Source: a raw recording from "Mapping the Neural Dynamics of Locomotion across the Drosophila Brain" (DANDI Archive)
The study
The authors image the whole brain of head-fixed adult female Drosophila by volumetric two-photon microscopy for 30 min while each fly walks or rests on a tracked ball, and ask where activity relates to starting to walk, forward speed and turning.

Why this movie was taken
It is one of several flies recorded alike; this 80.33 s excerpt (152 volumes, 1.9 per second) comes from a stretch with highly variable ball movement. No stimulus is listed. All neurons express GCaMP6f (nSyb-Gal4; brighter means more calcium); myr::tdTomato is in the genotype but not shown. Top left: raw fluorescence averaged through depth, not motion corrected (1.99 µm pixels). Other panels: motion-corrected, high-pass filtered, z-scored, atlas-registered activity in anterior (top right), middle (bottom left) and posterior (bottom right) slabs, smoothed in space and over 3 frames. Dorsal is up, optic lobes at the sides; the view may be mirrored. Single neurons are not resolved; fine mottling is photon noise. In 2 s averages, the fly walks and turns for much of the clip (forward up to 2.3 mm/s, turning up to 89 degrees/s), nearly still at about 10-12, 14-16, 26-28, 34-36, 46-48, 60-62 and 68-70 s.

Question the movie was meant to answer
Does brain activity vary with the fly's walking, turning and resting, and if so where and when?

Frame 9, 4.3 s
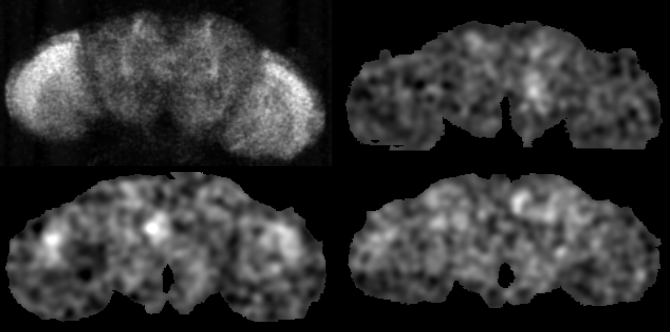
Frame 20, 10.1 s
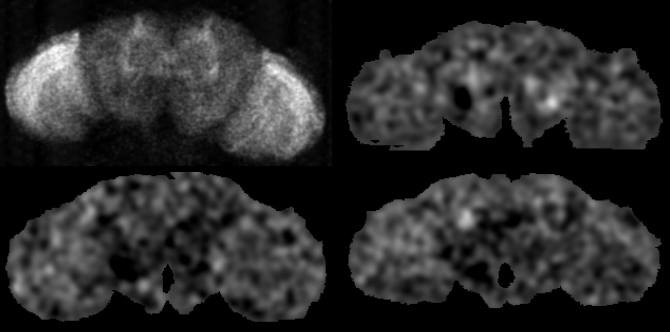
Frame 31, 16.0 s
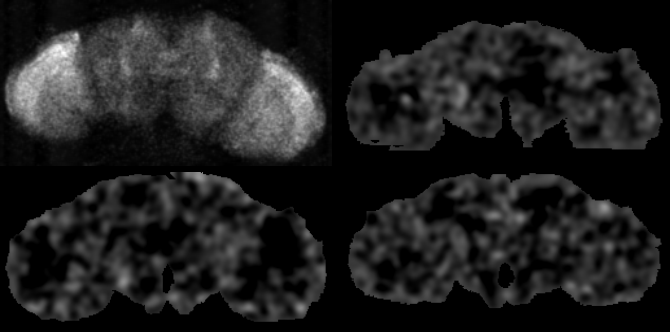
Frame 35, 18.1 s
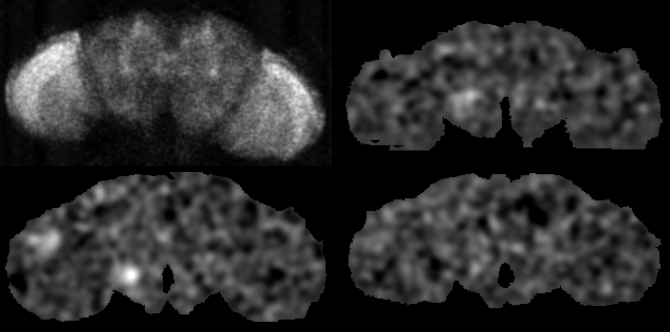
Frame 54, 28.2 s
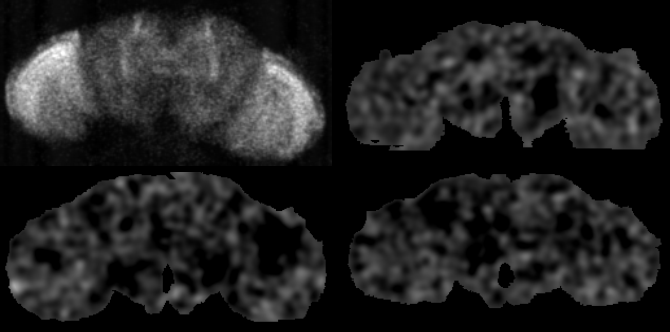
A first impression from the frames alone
The dominant optic lobe patch changes sides once, mid-clip, and mostly stays changed. Visual neurons at one compact site in each lobe give the strongest optic lobe events, and the favoured lobe appears to change slowly. Side A leads or is alone at 4.3-6.4, 13.3, 18.1, 20.2, 22.9 and 25.0 s. Side B leads at 41.0, 43.1, 45.8, 49.5-50.0, 54.8, 73.4, 75.5 and 80.3 s. The lows partly flip too: side B is deeper at 16.0, 27.1, 28.2 and 36.7 s, and side A at 45.8, 61.7 and 77.1-77.7 s, with 66.5 s an exception and both low at 70.8 s. A bias outlasting several walking bouts is not explained by momentary turns or by the half-second lag. It could be a slow change in net turn bias, gaze or side-specific visual gain, or a slow tilt that changes which layers are sampled.

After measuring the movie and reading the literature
Visual-lobe patches swapped stronger side once
In one walking, tethered fly, two mirror-image patches in the visual lobes both brighten during walking, but the stronger side changed once in 80 seconds, mostly because one patch grew dimmer for many seconds, through walks and rests; the cause is not known.

When this fly walks, a small dorsolateral site in each optic lobe brightens strongly. The first reader saw the stronger side change once, and it did. Side A leads in 5 of 5 bouts before 32 s. After 36 s side B leads in 4 of 5, strongly from 38 to 61 s and weakly later. This is one switch, in one fly.

The raw panel shows that it is not a product of filtering, z-scoring or display range. Patch A falls several percent relative to the tissue round it, while patch B rises little. 'Changing sides' is therefore mostly a fall on A. The raw panel also shows the rests, which are clipped in the activity panels: A is brighter at 3 of 3 rests before 30 s and B at 5 of 5 after 45 s, one of them nearly tied. Patch A's raw slope on central activity does not fall, but its level does. I read this as an offset added to a preserved walking response. The loss of slope in the clipped panels went against this and is explained by clipping only by inference.

Movement is the main worry. Motion measures track the index beyond chance, and with lobe brightness they remove about half of the switch. Yet measured shifts predict only -0.16% at patch A, of the wrong sign, and the rest of the lobe hardly changes. The raw panel averages many planes, which dilutes a focus change but would not remove a shadow or local deformation. The tdTomato channel would decide; it is not available. Nor can 80 s, taken from a stretch of variable ball movement, tell a switch from slow wandering: independent drift does as much in 2.2% of surrogates, for a pattern chosen after viewing.

Momentary turning is poorly supported by left-right proxies elsewhere in the brain, but signed turning is not supplied and slow steering bias stays open.

None of 5 other flies shows a clear exchange. One, fly_098, has a long one-sided epoch, though its raw patch exceeds its surround by little; two have weaker bias and two none clear.

The record does not mention this, and the paper could not be opened. The nearest paper I opened, PMC3012687, shows optic lobe activity alternating with chosen side in flight under competing motion. What may be new is a compact site, in a walking fly with no listed stimulus, with an offset lasting through rests. Its cause, including independent eye movement (PMC10103069), is untested.

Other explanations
(1) Tissue movement, tilt or a moving absorber over side A, about 27%. FOR: motion measures explain 47% of D (95% of circular-shift nulls 0.375 or less); with patches masked and lobe brightness added 57% (null 0.35), leaving about half of the switch (0.078 of 0.145); shifts alone explain 30%, leaving 0.111. The dim dorsal rim of lobe A changes too, 1.10 to 0.92. AGAINST: slow shifts are about 0.2 px; predicted change is -0.16% at A and +0.06% at B; the rest of the masked lobe has median early-late change 1.2% against 9.5% at the patch. A local shadow or deformation is not excluded.
(2) Independent slow drift of two patches, compatible with the best account: surrogate probability 2.2%. Residuals after central activity are uncorrelated overall (-0.03), slowly opposed (-0.63) and positive when fast (+0.44); with so few slow cycles, opposition is not established.
(3) Momentary turn direction, about 5%: only turning speed is supplied. Ventral and anterior left-right differences, used as unvalidated proxies, do not track D here (fast r 0.21, 0.17, within null). One proxy in fly_094 slightly exceeds its null (0.27 against 0.24); signs are inconsistent over six flies.
(4) Slow net steering bias, open: the posterior difference has slow r 0.86 with D here and 0.91 in fly_105, but 0.12, 0.04, -0.64, 0.24 in the others.
(5) Filtering, display or bleaching, under 5%: raw shows it, it is local and it partly recovers.

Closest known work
PMC3012687 (opened): nearest. Electrodes in both optic lobes of tethered flying flies facing competing motion; activity is raised on the side chosen for turning and lowered on the other, visual input unchanged, epochs about 3-20 s. Same: intrinsic optic lobe laterality that changes side. Differs: flight, moving scenes, locked to torque. Left as new: a compact calcium site, a walking fly with no listed stimulus, an offset lasting tens of seconds through rests.
PMC10168698 (opened): walking raises activity widely; mirrored components differ with turning; painting the eyes did not significantly change the walk fit. No slow lobe dominance in the passages read.
PMC6395010 (opened): antisymmetric turning activity in ventral areas and superior lateral protocerebrum; optic lobe components mostly light responses.
PMC10495430 (opened): activity related to running over seconds to a minute; residual ensembles often bilaterally symmetric.
PMC10103069 (opened): the two retinas can move independently and drift in darkness in a flying fly; a possible cause, not a test.
PMC9651947 (opened): locomotion changes gain of visual projection neurons.
PMC4841782 (abstract only): zebrafish alternate runs of left and right turns; other animal and region.

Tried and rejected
Lateral motion by phase correlation (a known shift was recovered) and by gradient regression with patches masked: too small, though statistically related to D. Gain loss on side A: suggested by the clipped panels, not seen in raw. Apparent flipped lows as a clipping effect: raw shows them. Running sum of turn proxies as a heading-like signal: in five of six flies within null, in fly_094 the ventral sum exceeded it (0.59 against 0.48), not consistent. Balanced exchange between the two sides: not supported, B rises little. One run stopped on a function argument before its motion part, which was redone.

